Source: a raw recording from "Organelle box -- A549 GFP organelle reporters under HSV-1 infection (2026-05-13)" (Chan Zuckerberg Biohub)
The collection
Live A549 human lung adenocarcinoma cells, each well carrying one GFP-tagged organelle marker, are filmed uninfected or infected with mCherry-tagged herpes simplex virus 1 (HSV-1) at MOI 3. For this marker there are 9 uninfected fields (well D4) and 16 infected fields (well C4). Fields of one well may overlap and are not independent replicates.

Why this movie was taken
It is one field of the uninfected control. Top left: GFP-tagged EEA1, marking early endosomes, as the archive's maximum projection, which may not span the cells' whole depth. Top right: label-free phase, reconstructed from brightfield, one plane. Bottom left: the virus's mCherry channel, which would fill infected cells, one plane. Bottom right: Hoechst (DNA), one plane. Spinning-disk confocal, 0.352 µm per pixel. There are only 8 frames, every 3 h from 0 to 21 h, timed from virus addition to the infected wells; cells can move, divide or detach unseen between frames. Fluorescence is reduced in size, shown at fixed contrast with gamma 0.7, and its brightest parts can saturate. Bleaching, drift and focus are not corrected. The field was not chosen for what it shows and may be uneventful.

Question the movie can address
Without virus, what do the EEA1 signal, the cells and their nuclei look like over 21 h, as a baseline for the infected wells?

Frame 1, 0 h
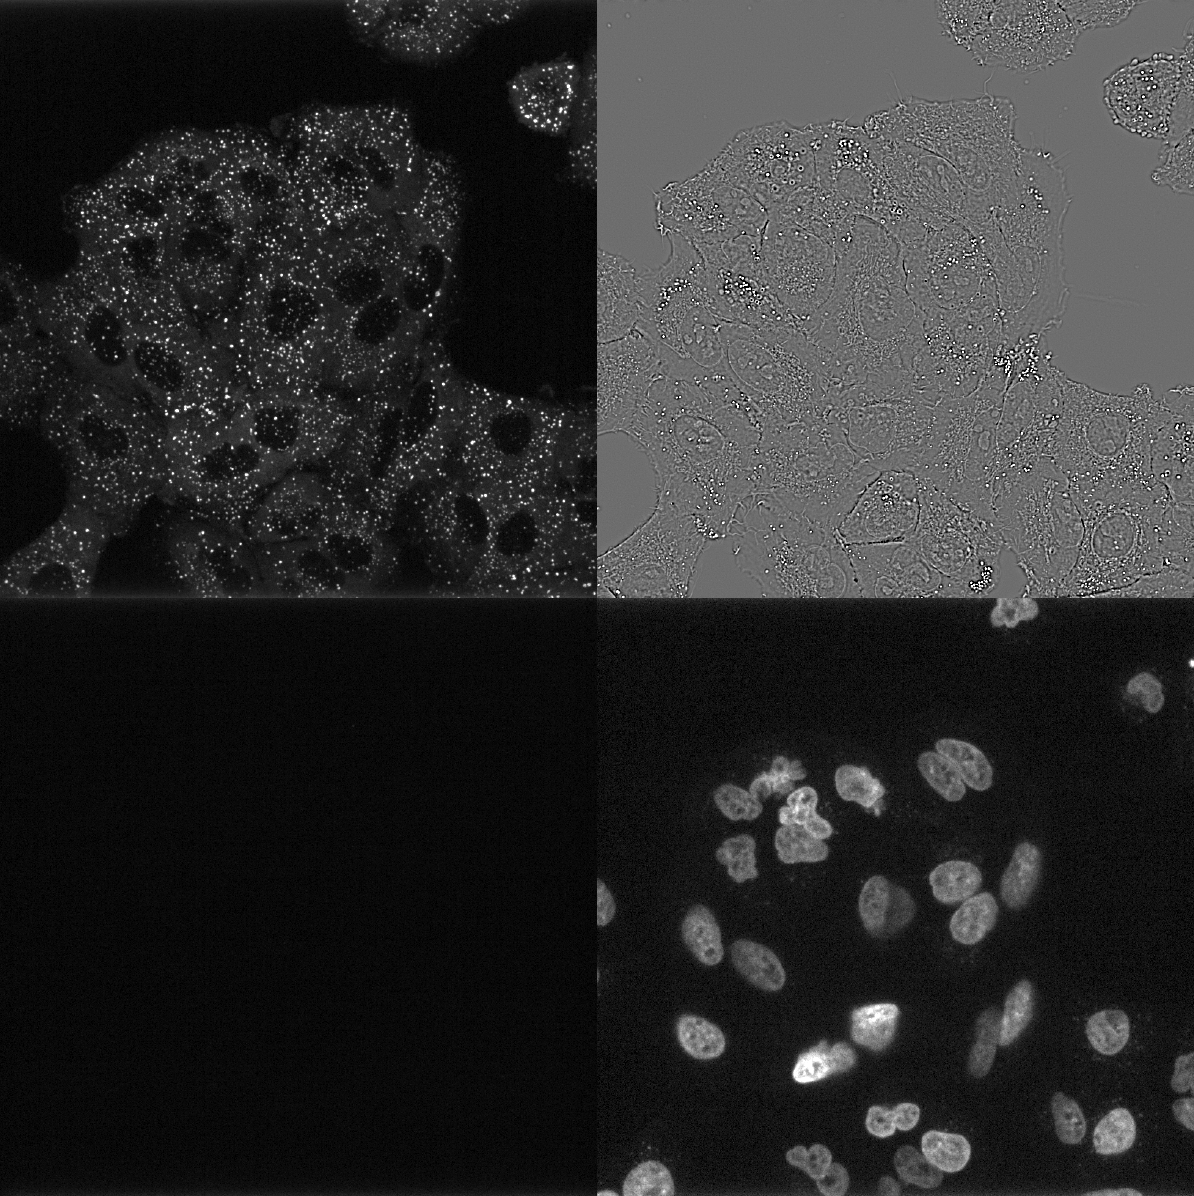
These A549 cells form a cohesive epithelial island, and GFP-EEA1 marks the early endosomes that receive and sort what they take in. From other work, EEA1 is a cytosolic tether that binds Rab5 and PI3P on endosome membranes and helps incoming vesicles fuse; cargo is then recycled or sent to lysosomes. Its puncta therefore report membrane-bound EEA1, and the haze between them probably the cytosolic pool. The infected wells ask whether HSV-1 alters this compartment; this well shows what it does without virus.

At the start, the endosomal system looks dispersed and well populated: well over a thousand separate puncta fill the cytoplasm and leave the nuclei as dark gaps. One compact cell apart from the main island carries about twice the field's density of bright puncta, perhaps because it is thicker and the projection stacks them. The cells are mostly spread and in contact, with thin free margins, and some hold clusters of refractile granules, possibly lipid droplets or vesicles. The mCherry channel is empty, as expected.

Many nuclei are smooth ovals, but several are lobed or budded and a few are unusually Hoechst-bright. Such irregularity, perhaps from faulty divisions or stress, is already present without virus, so nuclear deformity alone cannot indicate infection.

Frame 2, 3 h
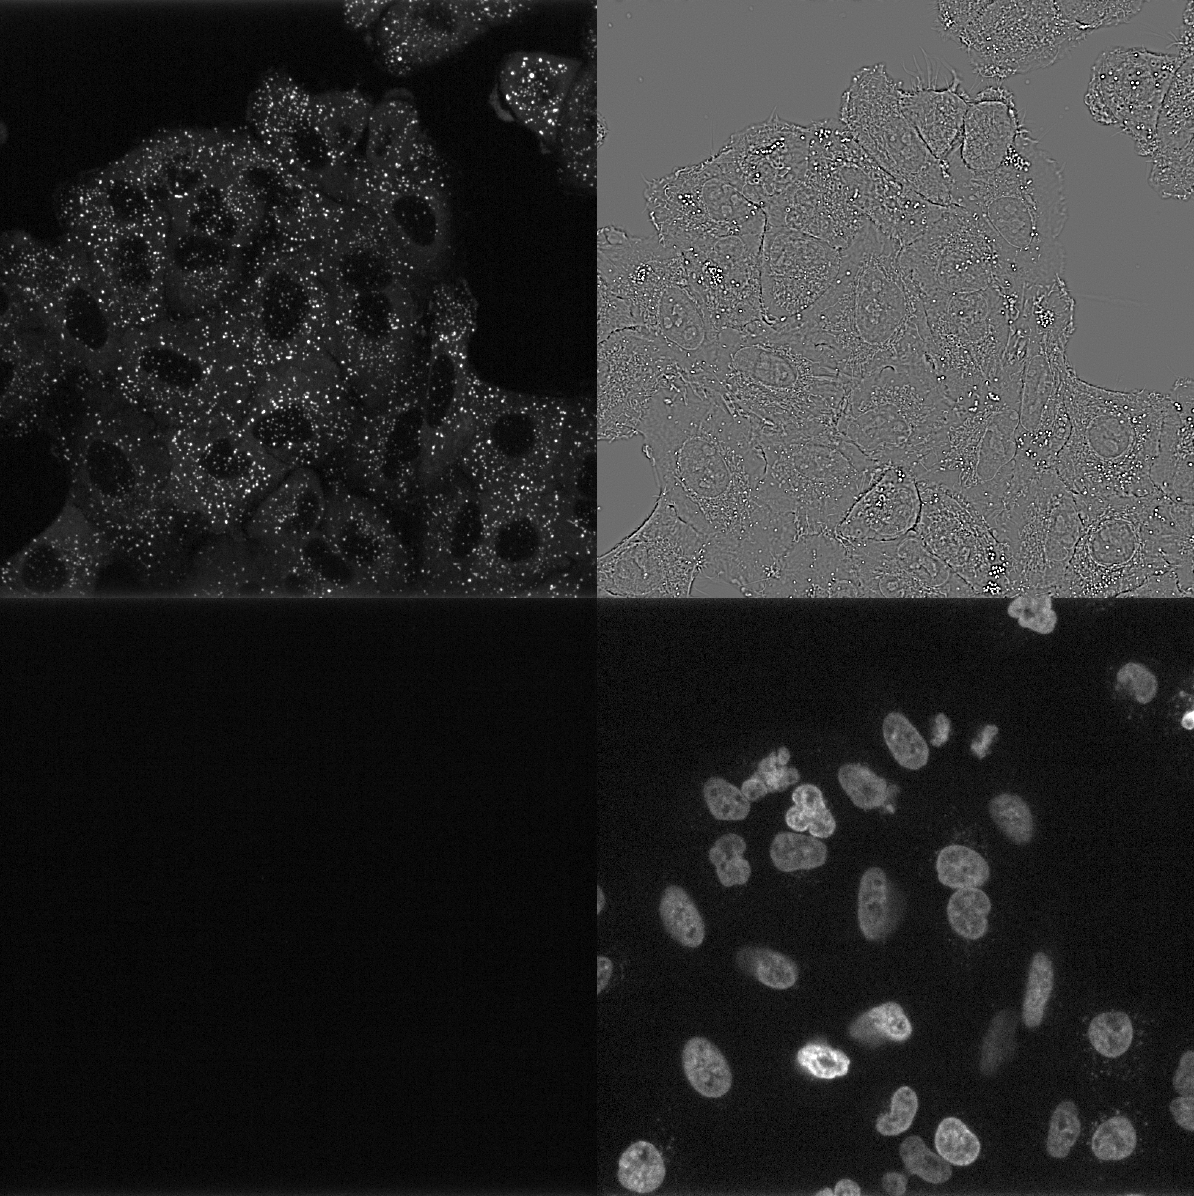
The uninfected island is still proliferating: one cell at its upper free margin is completing mitosis. Two small, compact Hoechst plates now lie apart, beside an oval nucleus, where a pair of ovals sat at 0 h; probably one of that pair divided. Phase shows two rounded-up daughters with a boundary between them, and fine projections at the edge that may be retraction fibres. This suggests late anaphase or telophase with cytokinesis under way, though metaphase fell between frames.

The daughters carry fewer bright EEA1 puncta than the spread cell beside them, but that neighbour is unusually well loaded, and the daughters' puncta are no sparser than the field's average. Endosome fusion may be restrained in mitosis, or rounding may change what is projected; one pair cannot tell. Elsewhere the endosomes remain discrete and scattered, so the compartment is holding steady while cells shift and remodel the margin.

Most lobed nuclei keep recognisable shapes, which favours a lasting abnormality over rapid apoptotic fragmentation. Faint Hoechst specks around several nuclei may be dye in vesicles or mitochondrial DNA. mCherry remains absent.

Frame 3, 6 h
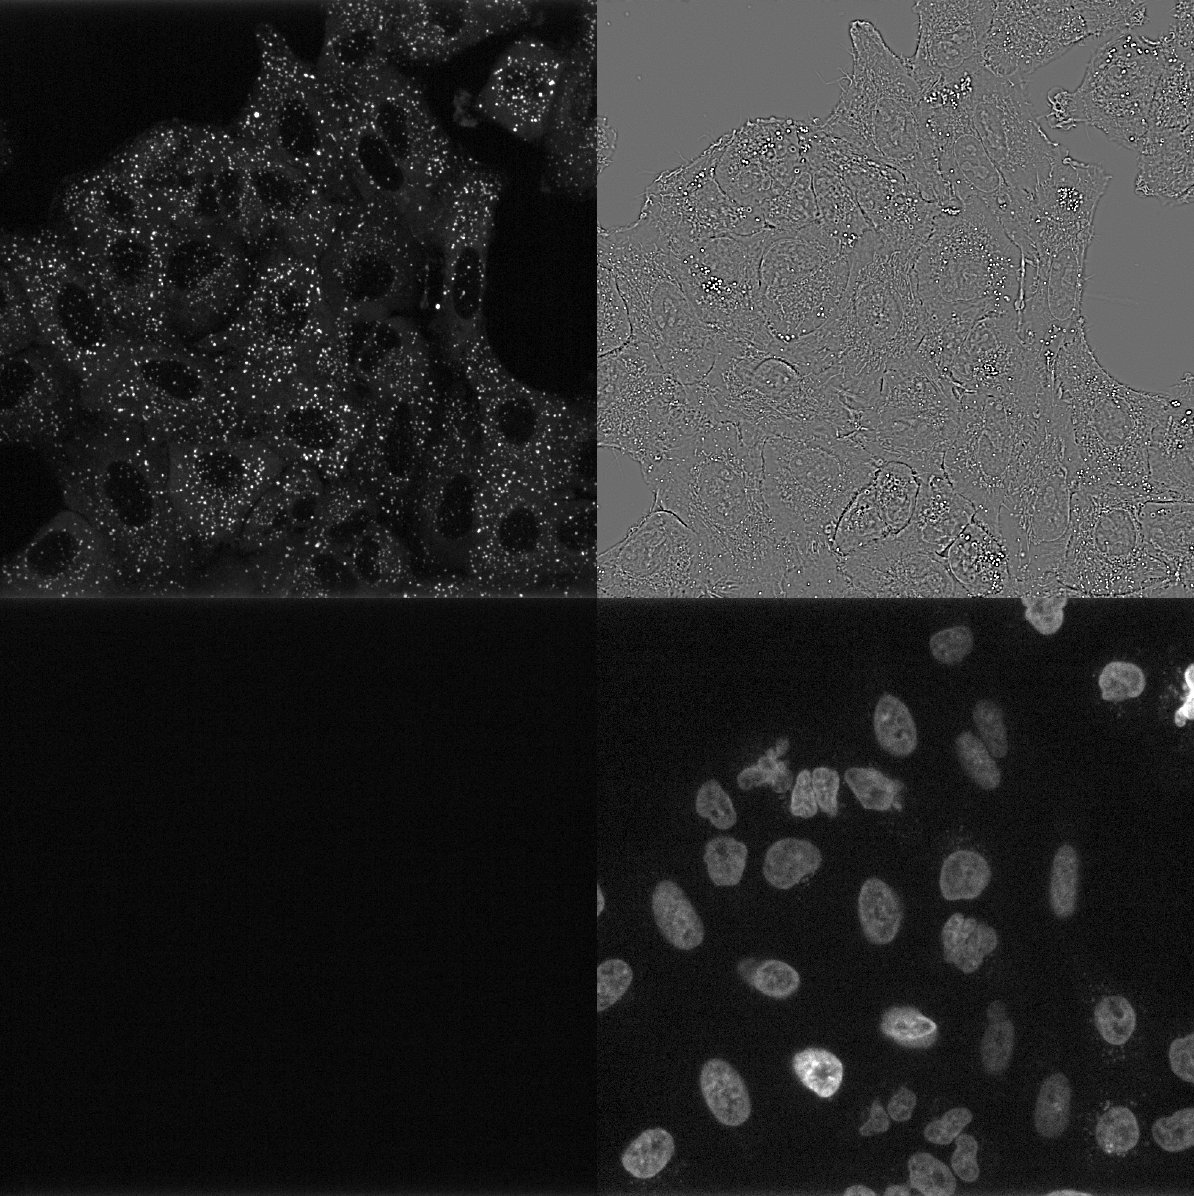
The mitosis seen at 3 h has finished: no condensed plates or rounded daughters remain near the upper margin, and three interphase ovals now lie there beside the original neighbour. Two are probably the daughters, but with 3 h between frames I can't say which. Spread cytoplasm around these nuclei holds many small EEA1 puncta at about the density seen in the daughters at 3 h, with few bright ones. The candidates therefore show no clear rebound after division; a low share of bright endosomes may outlast mitosis or belong to these particular cells.

The margin is also migrating. Spread cells now bridge the gap to the separate group, a neighbour extends a pointed protrusion, and a cell with a refractile granule cluster has probably crept along the free edge with its elongated nucleus.

The lobed nuclei are less fixed than I suggested: one has smoothed, one has become more furrowed, and the three-lobed one now appears as two abutting bodies. Forces from moving cells could reshape them, though rotation through a single plane could contribute. Elsewhere, EEA1 stays punctate and mCherry absent.

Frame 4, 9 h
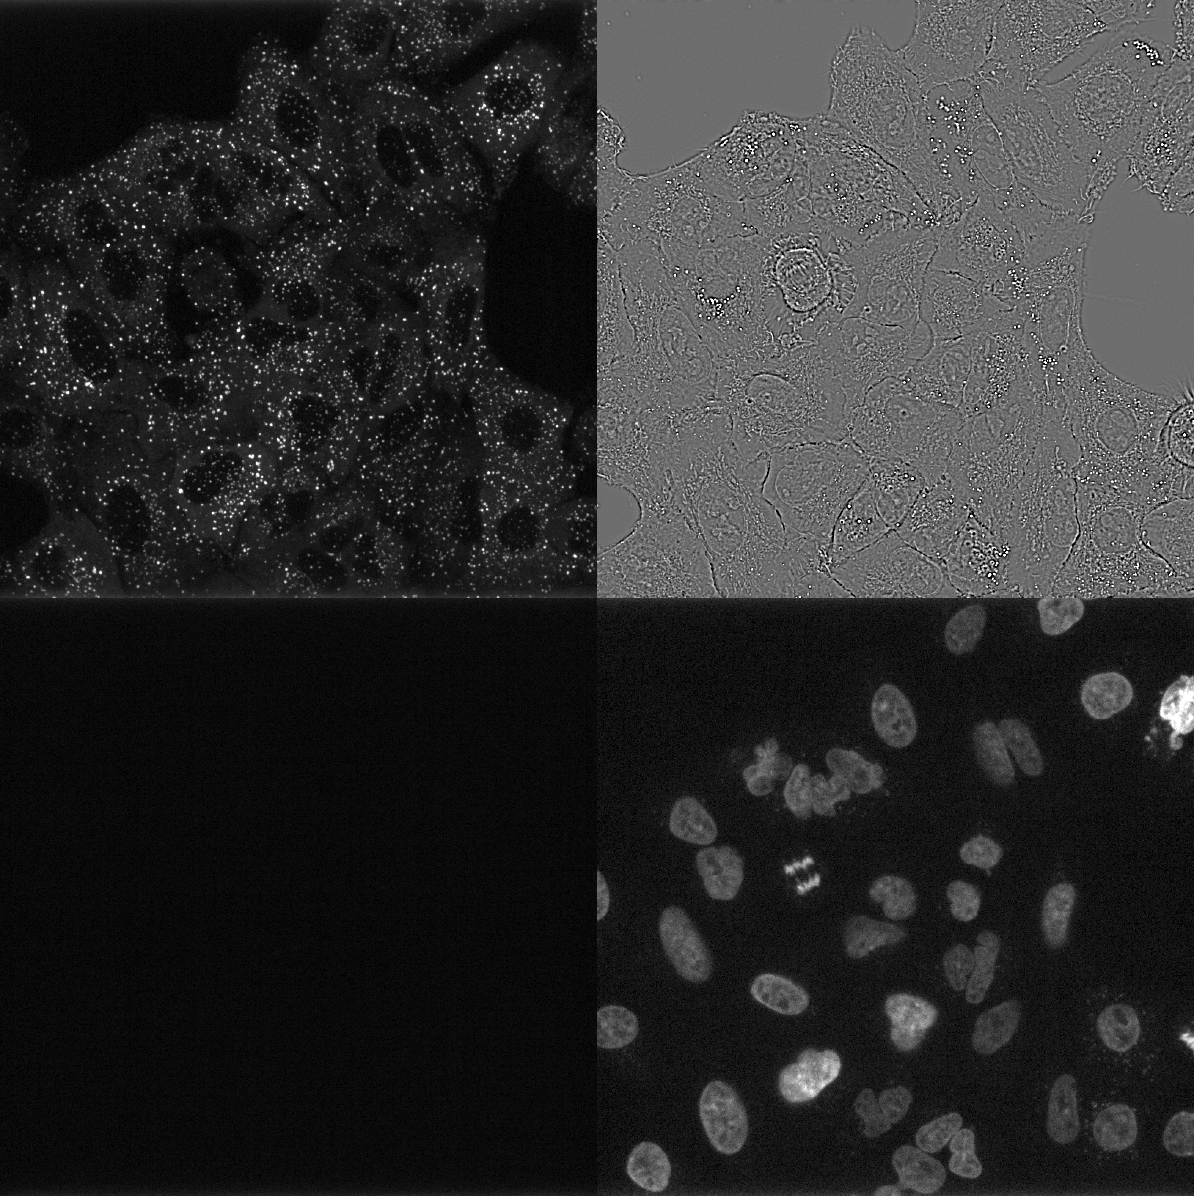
The uninfected island is in a burst of division. One cell within the sheet is in anaphase: its chromosomes form two parallel plates with faint chromatin between them, possibly lagging or bridging. It probably came from the large round nucleus there at 6 h. Phase shows the cell rounded up, with fine fibres tethering it to its surroundings. Its EEA1 is mostly haze with no clear nuclear gap, as expected if the envelope has opened to the cytosolic pool, and its few puncta lie mainly toward the rim. In other human cells EEA1 vesicles likewise tend to stay out of the spindle (PMC6163544). The cell was already poor in bright puncta at 3 and 6 h, so it is weak evidence for mitotic dimming. Condensed Hoechst in a rounded cell at the right margin suggests another mitosis.

Nearby, two single nuclei are now replaced by pairs of smaller ones, probably from divisions missed between frames; a lobed nucleus also became two adjoining bodies, by division or reshaping.

The compact cell has spread yet keeps bright puncta around its nucleus, so thickness alone probably doesn't explain them. Beside it, a spread cell entering from outside the field carries a very bright, many-lobed nucleus with small buds. Interphase EEA1 stays punctate; mCherry remains absent.

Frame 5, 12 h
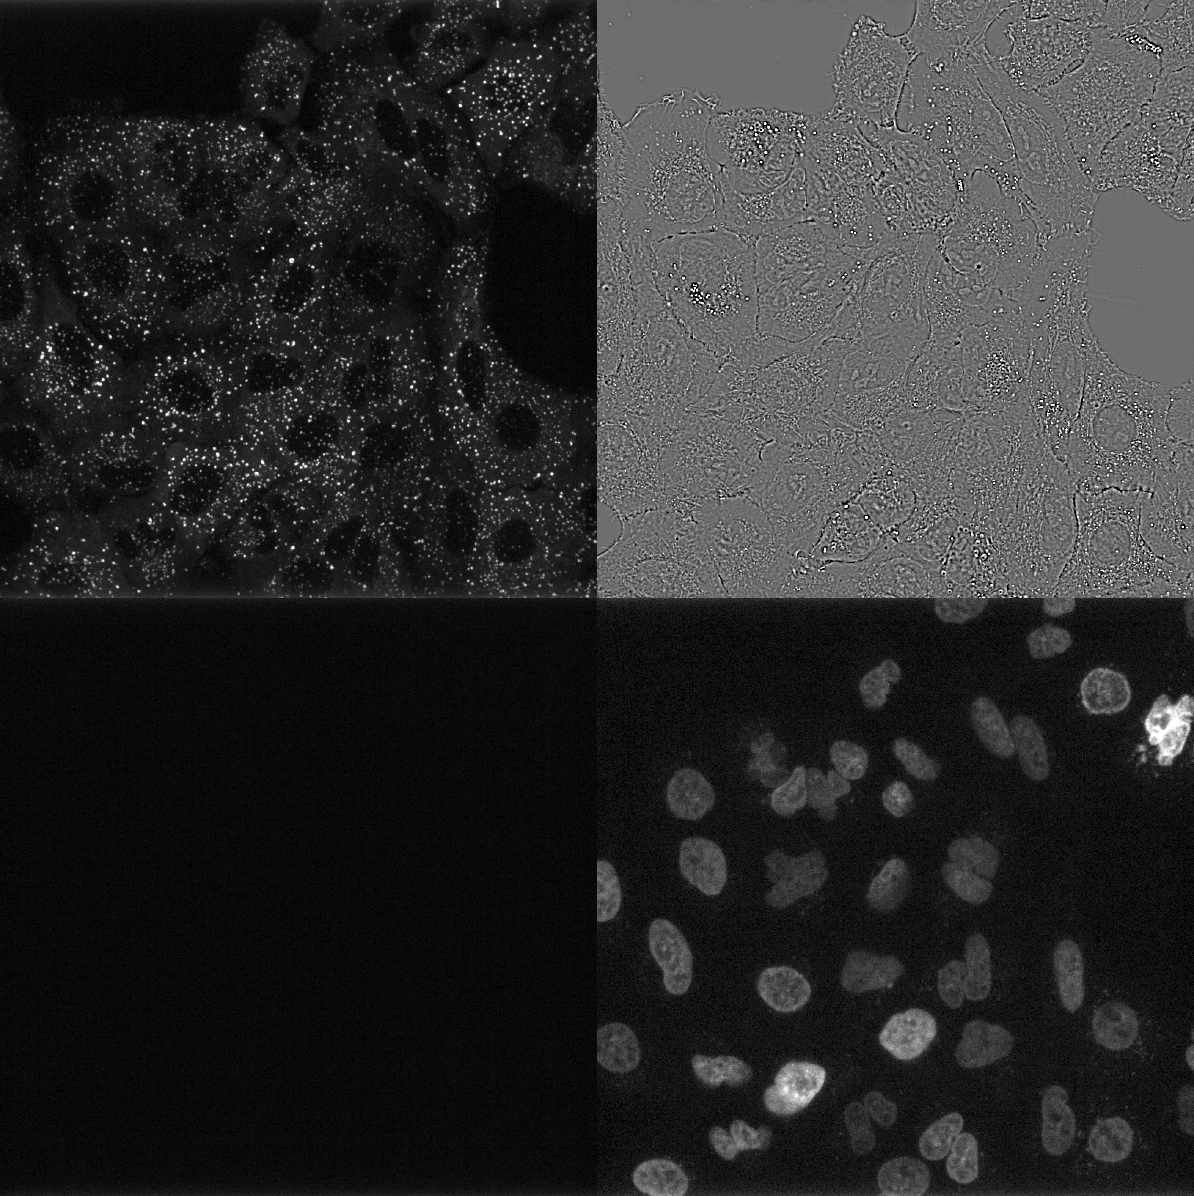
The anaphase cell from 9 h has left mitosis and flattened back into the sheet. Where its two chromosome plates lay, Hoechst now shows one broad, dim, deeply notched outline. That could be daughter sets that stayed joined, as the chromatin between the plates hinted, or two overlapping nuclei. Phase shows granular cytoplasm on opposite sides of it, as in two daughters lying back to back, but no clear boundary between them.

Other divisions went unseen. At the upper margin, the large oval nucleus is probably replaced by two smaller ones, one in a compact cell and one just inside the sheet, with about the same total Hoechst signal. Lower in the island, another large oval is replaced by two irregular nuclei. Several of these likely daughters are lobed, so division is one probable source of irregular nuclei, through missegregation or slow envelope reshaping.

EEA1 puncta again surround a dark nuclear gap in the former anaphase cell. They are more numerous than in the rounded cell but mostly dim, as before mitosis, so envelope closure and flattening explain the change well enough. The rounded cell at the right margin is gone, probably re-spread. The once-compact cell keeps bright puncta, while its chromatin now forms a rim and clumps, possibly early prophase.

A spreading cell pushes the upper margin outward with a ruffled edge; mCherry remains absent.

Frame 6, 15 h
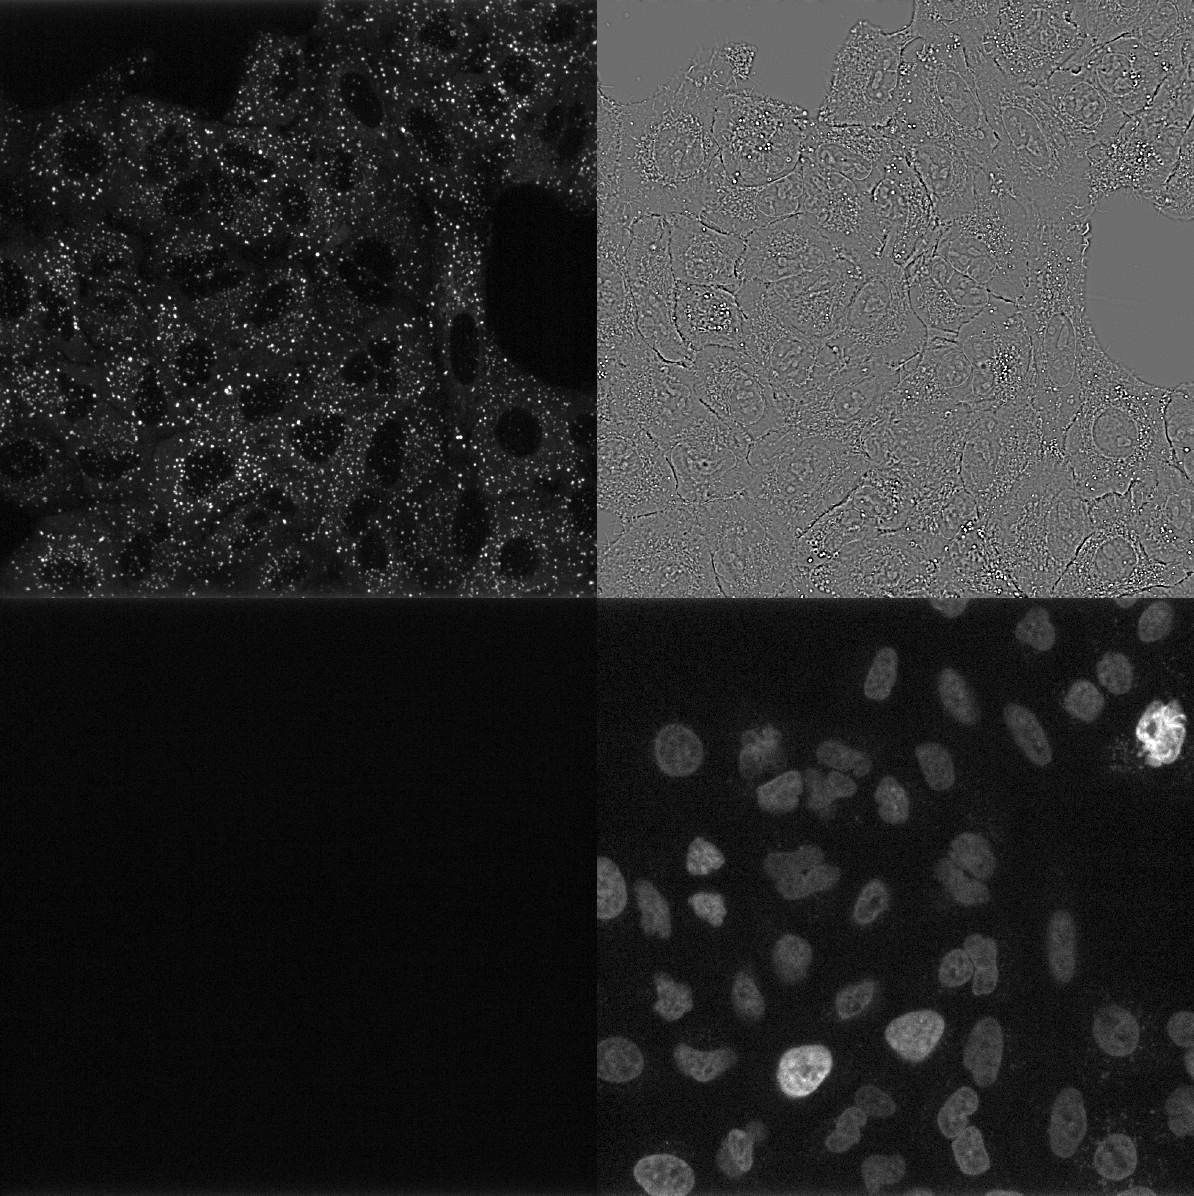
The uninfected island keeps dividing and growing more crowded. In the left of the sheet, one large oval nucleus has been replaced by two compact, irregular, Hoechst-denser nuclei. Phase shows them in two small, sharply bounded neighbouring cells, so these are probably early-G1 daughters; most of the parent's refractile granules appear in one of them. Their EEA1 puncta are about as dense as elsewhere but few are bright. That could mean endosomes were partitioned into smaller units, or fusion has not caught up, though thickness and low expression remain alternatives. Nearby, nuclei have multiplied beyond what this pair explains, suggesting other unseen divisions.

The once-compact cell's single nucleus is now two round ones, supporting the prophase suspected at 12 h. Bright EEA1 puncta surround both, so the daughters probably inherited or rebuilt that endosome population.

The former anaphase cell's chromatin is still one notched outline in Hoechst, but phase now suggests two nuclear contours side by side. Two overlapping nuclei therefore look more likely than one joined nucleus. Several other lobed nuclei have smoothed, including the probable daughter at the upper margin. The very bright nucleus stays coarse, ropey and many-lobed, as when it came into view, and its cell remains spread: this looks like a lasting abnormality rather than a new collapse.

At the upper margin a cell extends a long protrusion containing EEA1 puncta. mCherry remains absent.

